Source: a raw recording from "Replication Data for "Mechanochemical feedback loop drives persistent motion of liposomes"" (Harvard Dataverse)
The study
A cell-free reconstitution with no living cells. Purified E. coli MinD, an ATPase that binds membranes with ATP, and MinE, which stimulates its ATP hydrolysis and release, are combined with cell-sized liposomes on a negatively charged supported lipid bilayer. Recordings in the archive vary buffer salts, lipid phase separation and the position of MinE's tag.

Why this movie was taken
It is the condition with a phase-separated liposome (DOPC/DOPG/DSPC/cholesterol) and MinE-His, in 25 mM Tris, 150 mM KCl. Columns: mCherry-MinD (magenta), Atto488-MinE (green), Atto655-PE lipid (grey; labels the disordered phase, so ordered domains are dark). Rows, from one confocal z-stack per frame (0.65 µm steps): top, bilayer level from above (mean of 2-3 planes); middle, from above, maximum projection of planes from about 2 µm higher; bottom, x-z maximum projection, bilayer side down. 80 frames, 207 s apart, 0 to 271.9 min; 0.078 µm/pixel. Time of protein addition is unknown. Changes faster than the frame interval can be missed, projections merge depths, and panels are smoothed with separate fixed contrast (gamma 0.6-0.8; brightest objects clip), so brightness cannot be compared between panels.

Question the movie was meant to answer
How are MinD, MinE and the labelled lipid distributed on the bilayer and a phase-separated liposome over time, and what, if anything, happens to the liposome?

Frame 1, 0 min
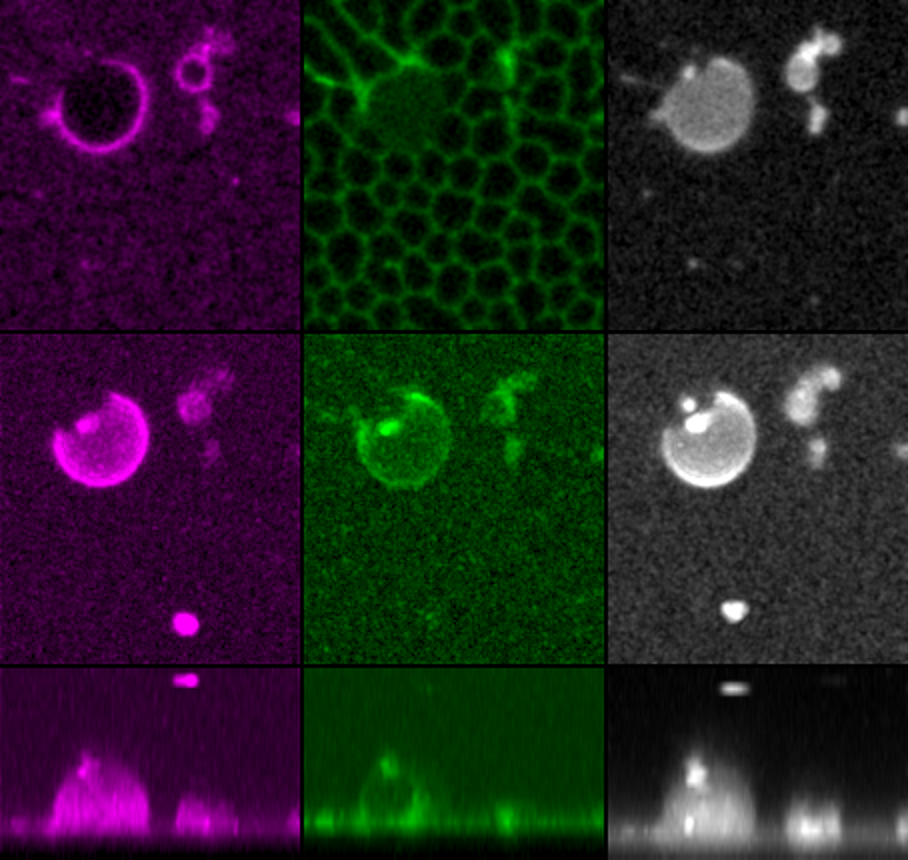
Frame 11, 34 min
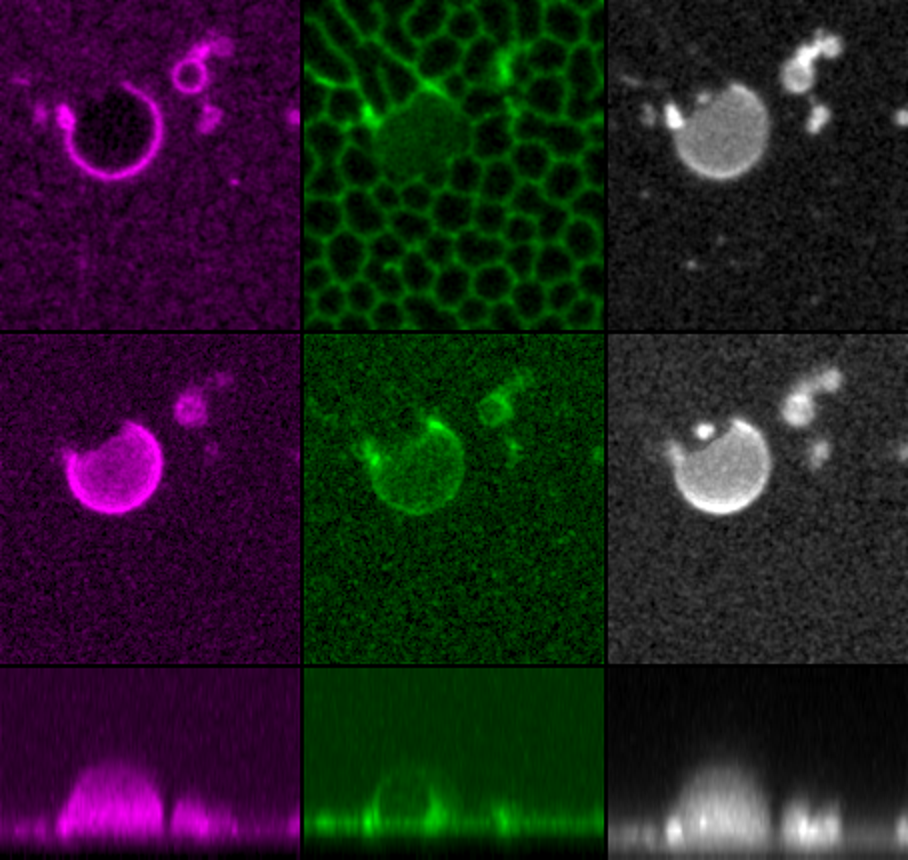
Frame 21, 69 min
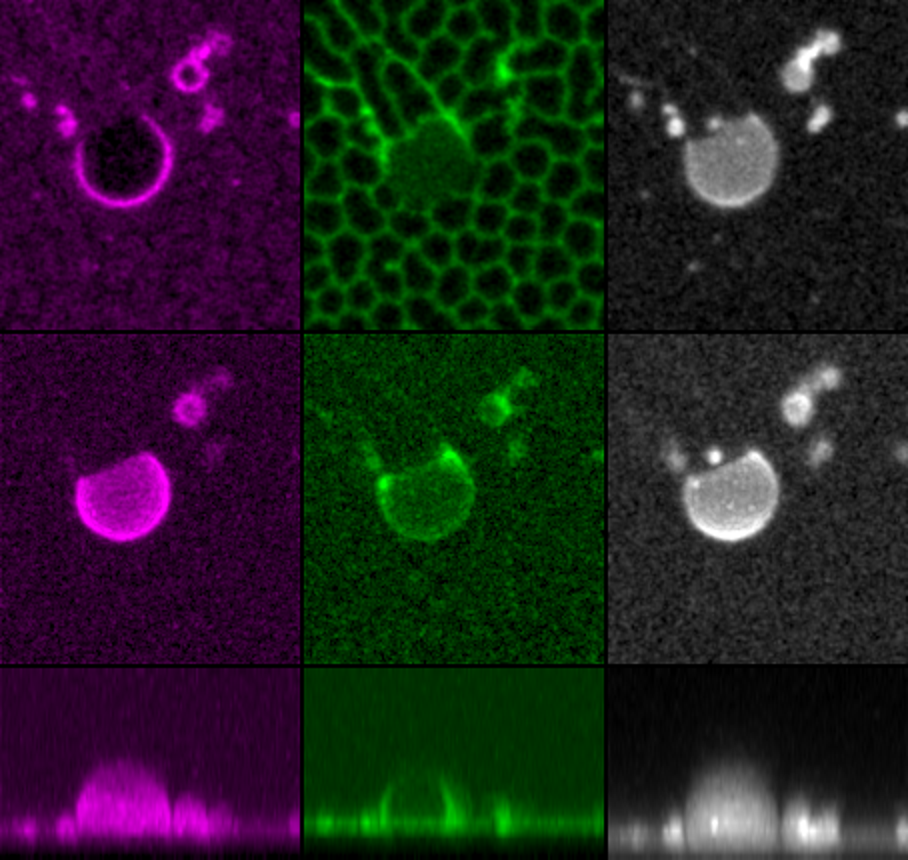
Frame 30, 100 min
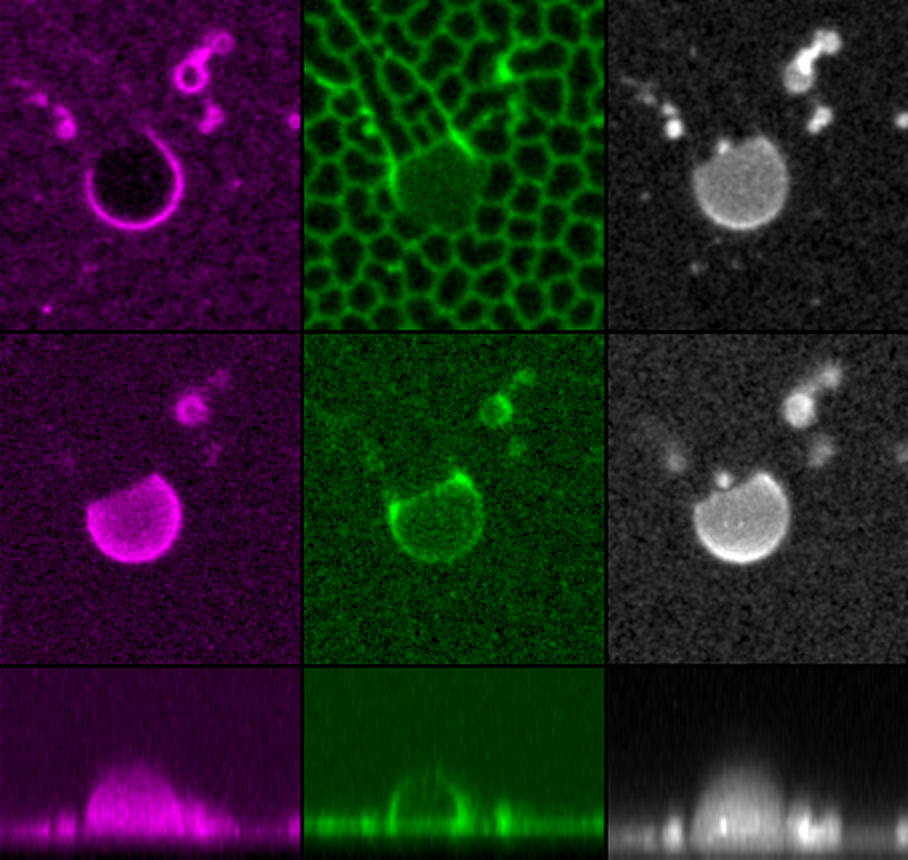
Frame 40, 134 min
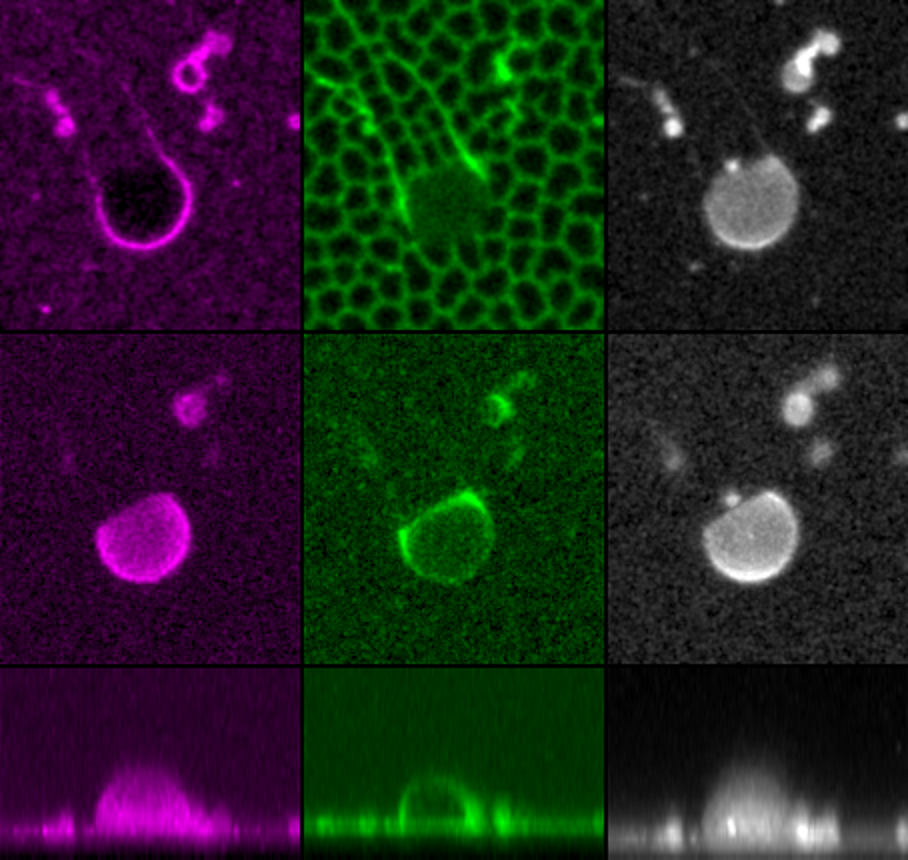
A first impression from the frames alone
The liposome crawls persistently, MinD-coated side first, across an almost stationary Min mesh. Seen: for over 200 min the liposome moves about 1.4 of its own diameters on one broad heading. The sector lacking MinD and disordered-phase lipid stays at the rear, while neighbours and most mesh compartments stay put. No travelling wave passes under or pushes it at this sampling, and compartments ahead keep their layout until covered. Known: MinD binds anionic fluid membrane and MinE stimulates its release. Inference: a fixed binding asymmetry on the liposome itself, set by its lipid domains, could bias adhesion or tension and make an ATPase pair with no motor or filament act as a propulsion system. Waves faster than 207 s and a pre-existing adhesion gradient are not excluded.

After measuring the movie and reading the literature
Liposome crawls MinD-side first; the paper's headline result
A cell-sized lipid bubble crawls for about three and a half hours across a nearly still protein pattern, MinD-coated side leading, then stops; the source paper is named after this kind of motion.

Cause is untested here: no recording without ATP, MinE, protein or phase separation was available. What follows is what is seen.

The liposome crawls. Fitted circles, corrected with neighbouring vesicles, give 10.9 um of net movement in 214 min along an 11.0 um path, about 1.5 diameters at 51 nm/min. Neighbours move less than 0.2 um, and the same displacement appears in the separate upper projection. The MinE mesh away from it moves less than 0.1 um, and mesh about to be covered keeps its layout; only mesh behind is rebuilt. MinD points within 10 degrees of the heading in 13 of 13 sampled frames up to frame 61.

Several measurements narrow the first reading. The MinD-dark rear arc shrinks from 75-95 to 10-25 degrees after about 155 min, while crawling goes on for nearly another hour; maximum projection could exaggerate that closure if the domain tilts. Upper-plane MinE is slightly front-biased during the fastest crawling and becomes rear-biased only as the liposome slows, although the bilayer-level rim is rear-biased throughout most of the movement. Changes in speed do not follow changes in the MinE rim and follow the MinD-dark arc only weakly; all levels drift with time.

The behaviour repeats in 3 of 3 liposomes seen from above in one other run, making 4 of 4 in two runs. They set off in different directions, within 60 degrees of their own MinD side in 78-81% of moving windows, then stall or wander. This argues against flow and drift. One liposome turns as its MinD side turns, so the asymmetry need not be fixed. The crops were selected by the authors, so no population fraction can be given.

The best explanation, about 65% likely, is asymmetric Min coverage biasing adhesion or tension at the contact rim. A self-written adhesion gradient, passive spreading and waves faster than 207 s remain possible.

Arrest here coincides with closure of the MinE rim around the front, but two run-3739 liposomes appear by eye to stall with the rim still open. That idea is therefore kept only at low probability.

None of the main finding is new. The record's title is "Mechanochemical feedback loop drives persistent motion of liposomes". The paper could not be opened, so its treatment of domains and arrest is unknown. The nearest paper opened, PMC7986748, shows MinDE spreading flat vesicles through adhesion. The step from there to crawling is what the source paper's title claims.

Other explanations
1) Stage drift, flow or global gradient: neighbours and mesh are still; 3 run-3739 liposomes start in different directions. About 3%.
2) Pre-existing or self-written adhesion gradient on the bilayer: not measured. Mesh ahead is undisturbed; the trail behind fits a self-written gradient, close to a feedback account. About 15%.
3) Fast Min waves: mesh correlation 0.97 between frames argues against waves that leave the mesh changed, but waves faster than 207 s are not excluded. About 7%.
4) Passive spreading, tether pulling or deflation: the side-view upper edge drops between frames 1 and 21 (first value affected by an attached bright vesicle), then is stable at rows 116-123 while crawling continues for 40 frames. Tethers trailing behind would pull backward. About 10%.
5) For the arrest only: ATP depletion or ageing; not separable here.

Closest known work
Source paper (no PMC id; not opened, title only): same data, same phenomenon.
PMC7986748 (opened, passages; nearest opened): MinDE oscillations spread flat vesicles on supported bilayers through adhesion and do mechanical work. Same: proteins, membranes, mechanochemical coupling. Differs: oscillation-driven spreading and tubules, not crawling of a round liposome over a static mesh. What is left beyond it, the crawling, is the source paper's title.
PMC12080341 (opened): vesicles drift passively along an imposed DNA-ligand gradient. Differs: external gradient, no ATPase.
PMC6823393 (opened, passages): gene-expressed Min patterns on and in membranes; no liposome motility in the passages read.
PMC11607352 (opened, passages): MinDE inside phase-separated vesicles deforms them; no crawling in the passages read.

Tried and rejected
Rim closure as a general cause of arrest: fits 1 liposome, contradicted by eye in 2, no correlation of differences. The first tracker for the other movies failed; the replacement is noisier in 3739-2 and late frames. Side-view 3841-4 edges mix motion with domain turning and were not used. Drift rejected. Could processing produce it? Maximum projection merges depths, so the MinD-dark arc and its closure could partly reflect a domain tilting out of the upper planes; per-panel contrast and gamma affect ratios and brightness trends, not positions. Displacement is seen in the bilayer-level mean and independently in the upper projection, against still neighbours. Clipping is at most about 1.4% of pixels. No repeated MinE frames (minimum difference 7.6). The crops were chosen by the authors, so the fraction of liposomes that crawl is unknown.

